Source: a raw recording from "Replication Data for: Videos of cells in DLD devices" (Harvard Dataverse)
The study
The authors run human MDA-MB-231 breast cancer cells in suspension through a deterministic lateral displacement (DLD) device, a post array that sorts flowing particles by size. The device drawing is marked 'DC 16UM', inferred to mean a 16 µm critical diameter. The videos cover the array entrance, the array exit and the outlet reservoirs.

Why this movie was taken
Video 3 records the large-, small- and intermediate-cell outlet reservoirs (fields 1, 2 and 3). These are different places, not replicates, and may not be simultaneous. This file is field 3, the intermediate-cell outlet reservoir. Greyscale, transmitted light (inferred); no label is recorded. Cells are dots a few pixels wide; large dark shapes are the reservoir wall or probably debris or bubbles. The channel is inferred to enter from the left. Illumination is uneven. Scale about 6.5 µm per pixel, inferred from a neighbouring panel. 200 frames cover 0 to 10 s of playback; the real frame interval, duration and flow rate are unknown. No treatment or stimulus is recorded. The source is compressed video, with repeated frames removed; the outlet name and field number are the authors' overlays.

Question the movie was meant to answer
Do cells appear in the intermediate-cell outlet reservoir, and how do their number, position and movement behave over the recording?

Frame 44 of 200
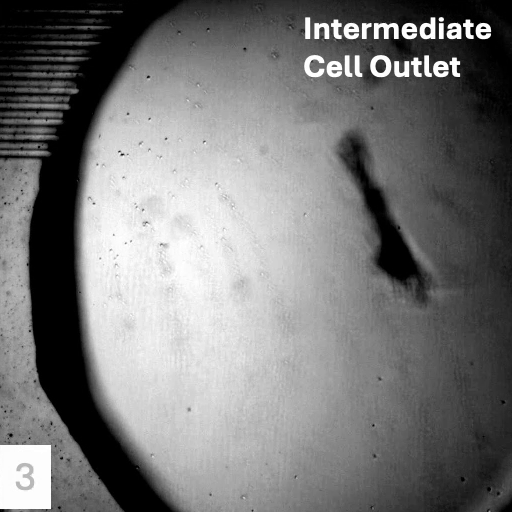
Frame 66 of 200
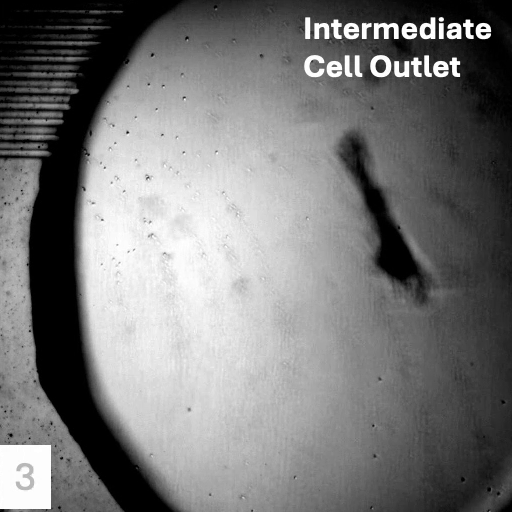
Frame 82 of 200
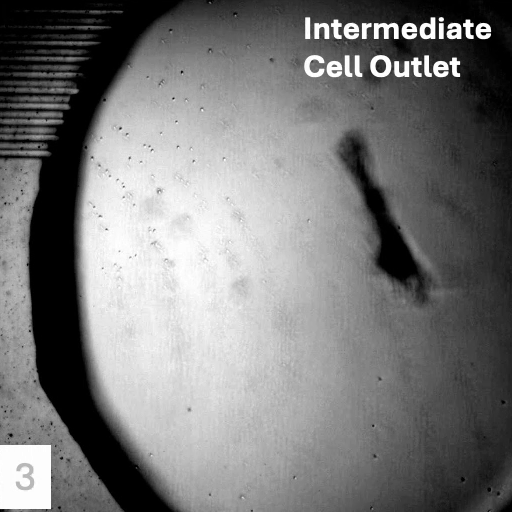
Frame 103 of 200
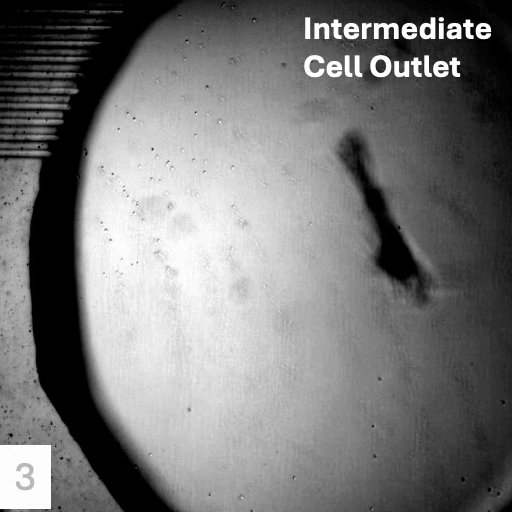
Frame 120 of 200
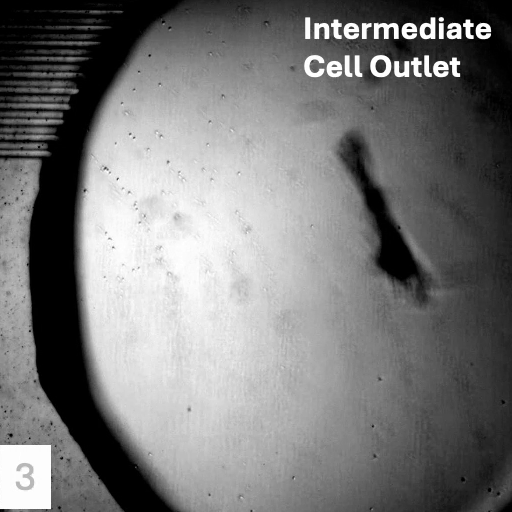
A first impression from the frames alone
One multi-cell group stays together as a single blurred spot to the end of the movie. The notes stop following this group around frame 103. The contact sheets seem to show it continuing as one discrete, increasingly diffuse grey spot. It passes over the second faint disc at about frames 120-160, emerges beyond it by about frame 171, and is still a single spot at frame 200. Its cells therefore share speed, direction and defocus for over 150 frames, while other neighbours separate or fade individually. Chance neighbours at different depths should be sheared apart, so a true loose aggregate is more plausible here than for any other group. An aggregate also sinks faster than single cells, which could explain the strong blur. An aggregate in the intermediate fraction would mean the array may be sorting clumps as well as single cells. Aggregation and sinking are inference; the overlap with the fixed disc leaves some doubt about identity.

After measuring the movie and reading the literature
Separate cells bunch together as flow slows
A dark spot that looks like a clump of cancer cells drifting through a collection well enters as a row of four distinguishable cells whose ends draw together as the liquid slows; whether the middle two are stuck together cannot be told.

The first reader proposed that a dark group leaving the wall near frame 35 is a true aggregate because it stays one blurred spot to the end. The spot is real: it is followed without jumps from frame 37 to 200, keeps most of its darkness, and exceeds the same pixels at other times by 4 to 17 standard deviations, including over the second fixed disc.

What cannot be tested comes first. Cells are unresolved after about frame 60, so later sticking is open, and the late spot size would suit a loose clump or free cells. The middle two cells do not fit free drift cleanly: they close from 3.2 to about 2 pixels, then stay near that distance and turn. That could be a touching doublet or the resolution limit.

The group as a whole is not a compact aggregate at entry. In raw frames 34-37 it is a row of four dots whose ends are clearly detached. The row closes from 16.8 to 6.2 pixels by frame 56 while speed falls from 4.1 to 1.6 pixels per frame; along-stream distance divided by speed stays at 3.6-4.05 frames. Cells on nearly one path in slowing fluid do this, since each reaches a place a fixed time after the one ahead. A rigid clump would not. Of four intervals, two follow the free-cell rule, one is intermediate and one, the middle pair, does not. The lead cell also shifts sideways relative to the core.

So the premise that chance neighbours must be sheared apart is not true along the stream here. In this movie 27 of 29 close pairs also closed, on average in proportion to speed, though with wide scatter; the other two movies did not repeat this. The group moves near the speed of most singles at the same places to frame 90; at frames 105-140 it is faster than the one single available each time. A free-drift model gives a spread like the spot's, but misplaces its centre by up to 9.9 pixels late.

Long visibility is explained by summed darkness, four to six times a single's (inference). It is not unique: 7 of 65 long tracks are strong moving objects, two of them being this same group before and after the disc.

Processing did not create the row: it is seen in single raw frames. Compression, removal of repeated frames and 6.5 µm pixels do limit what is resolved, and the merging into one spot is partly a resolution and defocus effect. The three-frame averaging affects only later tracking.

Clusters in an intermediate DLD outlet are known for beads, and DLD of breast-cancer clusters is established. The record mentions no clumping. I judge this mainly ordinary flow at low resolution, with no evidence that the array sorted a four-cell clump.

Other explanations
1) All four cells bound as a loose aggregate from the exit (about 4%). For: one spot for over 150 frames. Against: detached ends, 2.7-fold closing, rearrangement. A very loose, stretchable tether is not strictly excluded.
2) The middle two are a doublet, with two unbound neighbours (about 13%). For: 1.7-2.2 px apart from about frame 40 and turning together. Against: gap and 3.2-3.5 px separation at frames 34-35, closing as speed drops. Pixel size prevents a decision.
3) Cells stick after converging, from about frame 60 (about 7%). Untestable; nothing requires it.
4) Identity swap or fixed disc mistaken for the group (about 1%). Against: continuity, signal, z values.
5) Faster sinking causing the blur: not shown. Singles dim too (example peak 77 to 33), speeds match to frame 90; depth and its direction are not measurable.

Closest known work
Nearest: PMC13118485 (opened, passages): three-outlet bead DLD; the intermediate outlet held single 7 and 10 µm beads and small clusters, mainly pairs of 7 µm beads. Same: clusters in an intermediate DLD fraction. Differs: beads, measured at 10-20x; no cells or reservoir flow.
PMC5446400 (opened, passages): two-stage DLD recovering cultured breast-cancer clusters of 2-100+ cells. Same: DLD displaces breast-cancer clumps. Differs: purpose-built cluster chip, blood, verified clusters.
PMC10933397 (not opened, abstract only): inertial separation of tumour cells and clusters; different device.
Shrinking spacing in slowing flow is elementary kinematics (established knowledge); one search found no paper on this case. Left as new: nothing beyond this single low-resolution example.

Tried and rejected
A median background was replaced by the 80th percentile so slow spots are not subtracted. Backward tracking before frame 37 locked on to other cells, so the row was measured in raw, upsampled frames. A four-spot fit on raw frames tested each interval: 2 of 4 passive, 1 intermediate, 1 not. The pair test agreed on average only in the main movie (quartiles 0.87-1.26; correlation of closing with speed ratio only 0.13) and not in the other two. A late speed excess (0.79 against 0.58 px/frame at frame 140, also 0.80 against 0.64 at 105 and 0.69 against 0.50 at 120; one single each) goes against a perfect match and was not explained; depth difference or peak hopping between lobes is possible. Some early singles crossed more slowly (1.06 against 2.03, 0.90 against 1.53). No depth, settling or true time scale could be derived.

